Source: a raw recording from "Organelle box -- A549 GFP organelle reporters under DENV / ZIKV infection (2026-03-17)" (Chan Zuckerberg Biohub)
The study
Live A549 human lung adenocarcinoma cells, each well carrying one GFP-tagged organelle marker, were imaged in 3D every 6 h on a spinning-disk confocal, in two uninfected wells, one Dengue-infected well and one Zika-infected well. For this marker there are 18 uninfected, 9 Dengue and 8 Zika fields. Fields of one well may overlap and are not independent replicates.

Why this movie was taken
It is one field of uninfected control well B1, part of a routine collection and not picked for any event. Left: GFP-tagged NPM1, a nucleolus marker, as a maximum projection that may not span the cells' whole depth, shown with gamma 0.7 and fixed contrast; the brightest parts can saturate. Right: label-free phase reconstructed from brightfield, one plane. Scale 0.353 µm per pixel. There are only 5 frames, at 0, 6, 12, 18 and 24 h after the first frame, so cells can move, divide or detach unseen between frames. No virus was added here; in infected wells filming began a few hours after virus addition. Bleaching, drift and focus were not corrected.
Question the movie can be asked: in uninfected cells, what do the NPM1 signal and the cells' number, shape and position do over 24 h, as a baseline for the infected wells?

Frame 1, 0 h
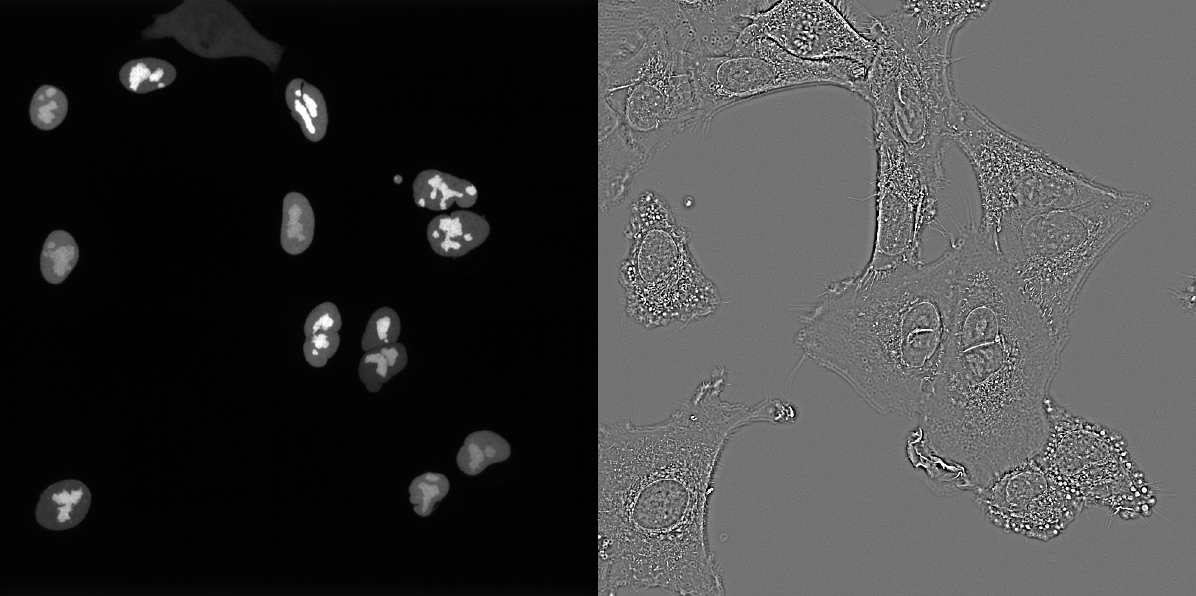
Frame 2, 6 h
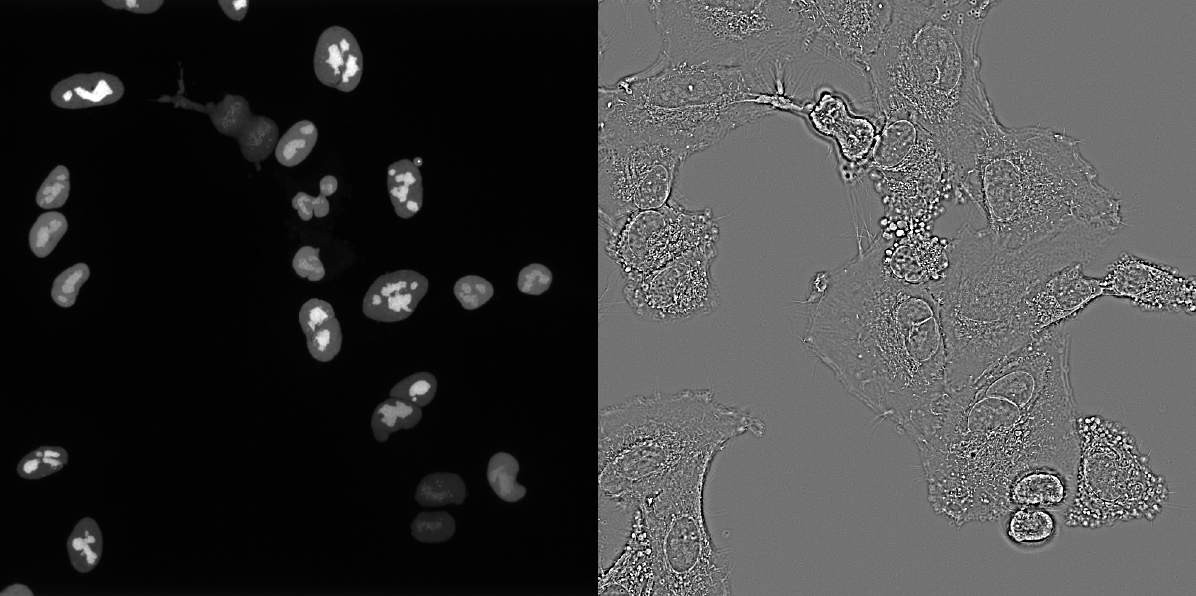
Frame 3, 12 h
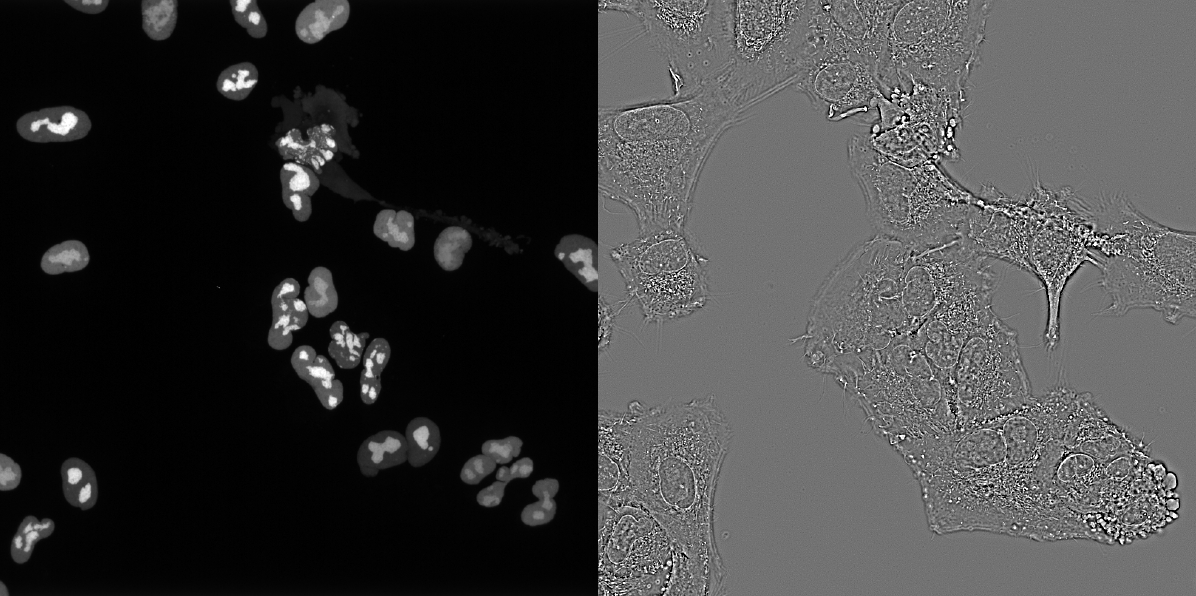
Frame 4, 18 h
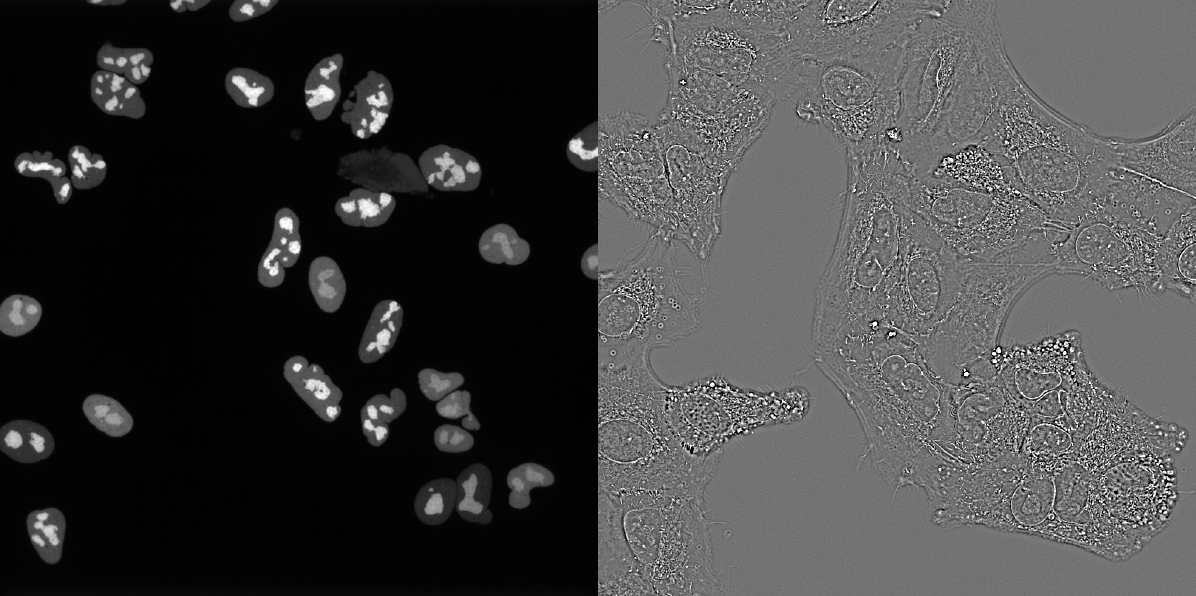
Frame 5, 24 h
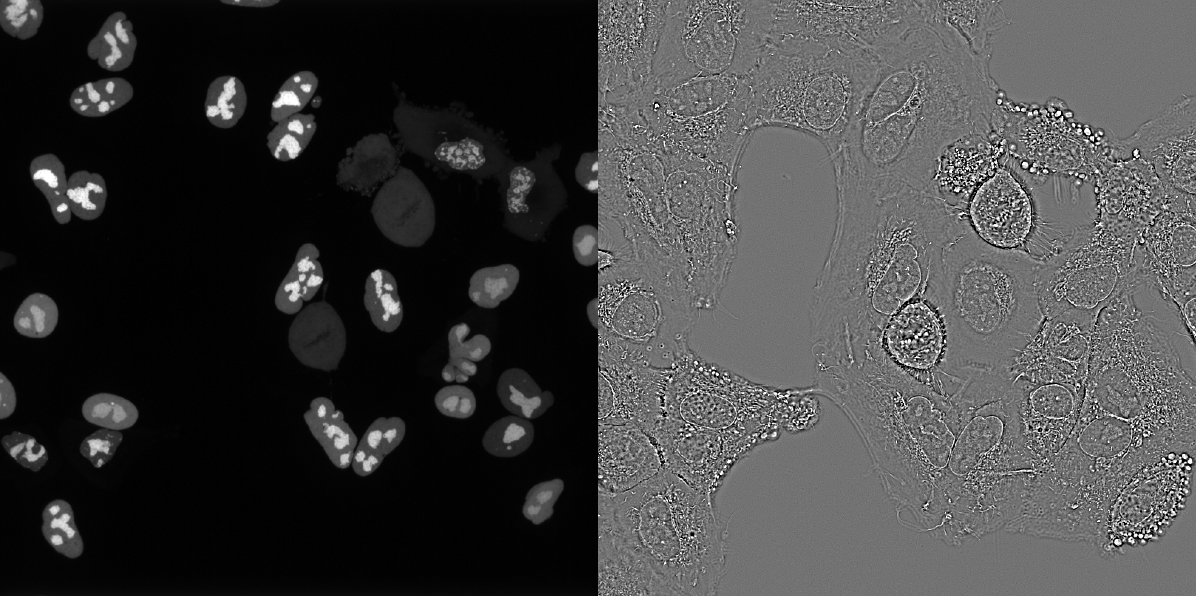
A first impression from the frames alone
Neighbouring nuclei differ in how NPM1 is partitioned, not just in how much they have. Seen: some nuclei combine a brighter nucleoplasm with dimmer, blurred nucleoli, while neighbours combine a darker nucleoplasm with very bright nucleoli. Both kinds are present in every frame. The notes attributed this mainly to unequal tag expression, but simple scaling of one expression level should raise or lower both compartments together. Inference: the weak-contrast nuclei may have less ribosomal RNA synthesis, a different ratio of tagged to untagged NPM1, a differently edited allele that binds nucleoli poorly, or excess protein that saturates nucleoli. The state matters because nucleolus-to-nucleoplasm ratio is a likely stress readout in infected wells, and a mixed baseline could mimic an effect.

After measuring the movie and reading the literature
Two discrete NPM1 nucleolar states share each culture
In this field of uninfected cells, nuclei fall into two groups: in 60 of 98 measurements the nucleolus protein NPM1 is about five times brighter in the nucleolus than around it, and in 38 it is only about twice as bright, a split that brightness, nuclear size and blur do not explain.

What cannot be tested here comes first. The data hold no genotype, no total NPM1 and no rRNA measurement, and frames are 6 h apart. The cause of what follows is therefore inferred, and inheritance is only suggested.

NPM1 is an abundant protein of the nucleolus, and its loss to the nucleoplasm is a recognised stress readout. If nuclei differed only in how much tagged protein they hold, nucleolus and nucleoplasm would rise or fall together. Instead, in this field, 60 of 98 nucleus-frames have nucleoli about 4.8 times brighter than nucleoplasm and 38 about 1.9 times, with 3 between 2.4 and 3.2; two groups fit better than one in each of the five frames separately. The low group has dimmer nucleoli and brighter nucleoplasm. Matching for intensity or area leaves the split. The maximum projection keeps the brightest plane rather than summing depth, so thickness should not create it; blur large enough would visibly soften nuclear edges, which differ only slightly. Linear 3D stacks were not available to close this fully. The observation is confirmed, except that nucleoli are hardly blurred.

Low nuclei also occur in four of five other movies, covering all four wells together with this one, but unevenly: none of 100 in another field of the same well. Counts in infected fields include dying or mis-segmented nuclei.

Are these lineages? In this movie low nuclei are neighbours far more than chance, and small all-low nuclei follow a division. A second movie shows similar local groups by eye, one at an intermediate ratio. But the clustering test fails in the three other movies with enough low cells, and linking in one shows no persistence.

Low cells tend to be more granular in phase in four movies, also after allowing for crowding and nuclear size. The class may therefore mark a distinct cell type or state, not only a poor tag.

I favour, at about 55%, a mixed reporter line whose tagged NPM1, or its ratio to untagged partner, differs. Precedents were read: shortened NPM1 lies in nucleoplasm and nucleolus, mutant location depends on wild-type partners, and edited clones carry diverse alleles. A real cell-state difference is the main rival. Saturation is unlikely because low nuclei hold less signal.

No paper accompanies the data, and none found reports this split. What seems new is the coexistence of two partition levels in one reporter culture. In practice, average nucleolar contrast from a single field could reflect the mix of classes rather than infection, so nuclei should be classified first.

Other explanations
1. A lasting cell state or subclone with different nucleolar physiology (about 30%). For: low cells are more granular in phase around the nucleus: AUC 0.78 main (38 v 60), 0.79 A1_5 (27 v 49), 0.81 DENV5 (16 v 73), 0.65 ZIKV8 (27 v 102). With nuclear area, nearest-neighbour distance and frame in a model the low effect remains x1.32, x1.50, x1.37 and x1.19 (no confidence intervals). Low nuclei are smaller in main (1120 v 1560 px). Pooled, the phase nucleolus matches GFP less well (0.083 v 0.182). Against: in main the phase nucleolar step does not differ (p 0.21); the pooled phase result includes infected, dying cells; nucleoli keep their share of the nucleus (0.40 v 0.43); 6 of 38 low are below the high median in granularity; within high cells granularity hardly follows ratio (r -0.05 to -0.28).
2. Transient cycle or early-G1 state (about 6%). Against: low in 5 of 5 frames, in nuclei up to about 1,700 px. For: at least two 24 h calls belong here, and some low nuclei in A1_5 at 18 h are newly divided.
3. Excess protein saturating nucleoli (about 4%). Against: low nuclei have lower mean signal (246 v 306); ratio does not fall with intensity within class (r +0.23, +0.11).
4. Projection, focus, display or segmentation (about 3%). Against: d-prime 4.36 with or without gamma; sigma 6-12 px of blur would be needed, while rim slope differs only 0.232 v 0.261. That difference is significant, so a small optical contribution is not excluded.
5. Another reporter line or contaminating cells (about 2%). Against: signal is nuclear and nucleolar; not tested otherwise.

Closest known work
Nearest opened: PMC3902904 (keyword passages): in HeLa, EGFP-B23.1 is mainly nucleolar, EGFP-B23.2, lacking the C-terminal 35 residues, lies in nucleoplasm and nucleolus, and EGFP-B23.3 is clearly visible in nucleoplasm. Same: altered NPM1 gives a nuclear weak-contrast pattern. Differs: separate transient transfections. Left as new: two discrete partition levels side by side in one reporter culture, and their tie to granular cells.
PMC5383266 (passages): location of tagged C-terminal mutants depends on subtype, wild-type partner and endogenous level, through hetero-oligomers. Differs: mutants go to cytoplasm; transfection.
PMC11037917 (passages): split-mNeonGreen clones carry diverse alleles, so cloning is advised. Same kind of cause; differs: anillin and RhoA in iPSCs, compared by brightness.
PMC4402611 (passages): heterozygous knock-in lines can carry a frameshifted untagged allele (zyxin). Not NPM1.
PMC5133708 (passages): stress moves EGFP-NPM1 to nucleoplasm. Induced and acute.
PMC13336877 (passages): PRC2.1 loss lowers NPM1 pentamers and disturbs nucleoli. Not cell-to-cell.
PMC13663732, PMC5827731, PMC6265330 (search abstracts only): NPM1 phase separation and oligomer state.

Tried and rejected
Position-only linking as proof of inheritance: informative in main, not in A1_5. Spatial clustering outside main: not significant in A1_5, ZIKV8 or DENV5; 4 low nucleus-frames in A1_6 and none in B1_8 are too few to test. Third mixture component at 1.14 in main: segmentation error, removed. A third level near 2.5 in A1_5: favoured by BIC there but not in main, left open. Blur, gamma, area, mean intensity: none explains the split. Crowding and nuclear area as the cause of granularity: effect remains. Mitotic signal as a dose measure: too few cells of known class. Infection effect: not testable on one field per virus.

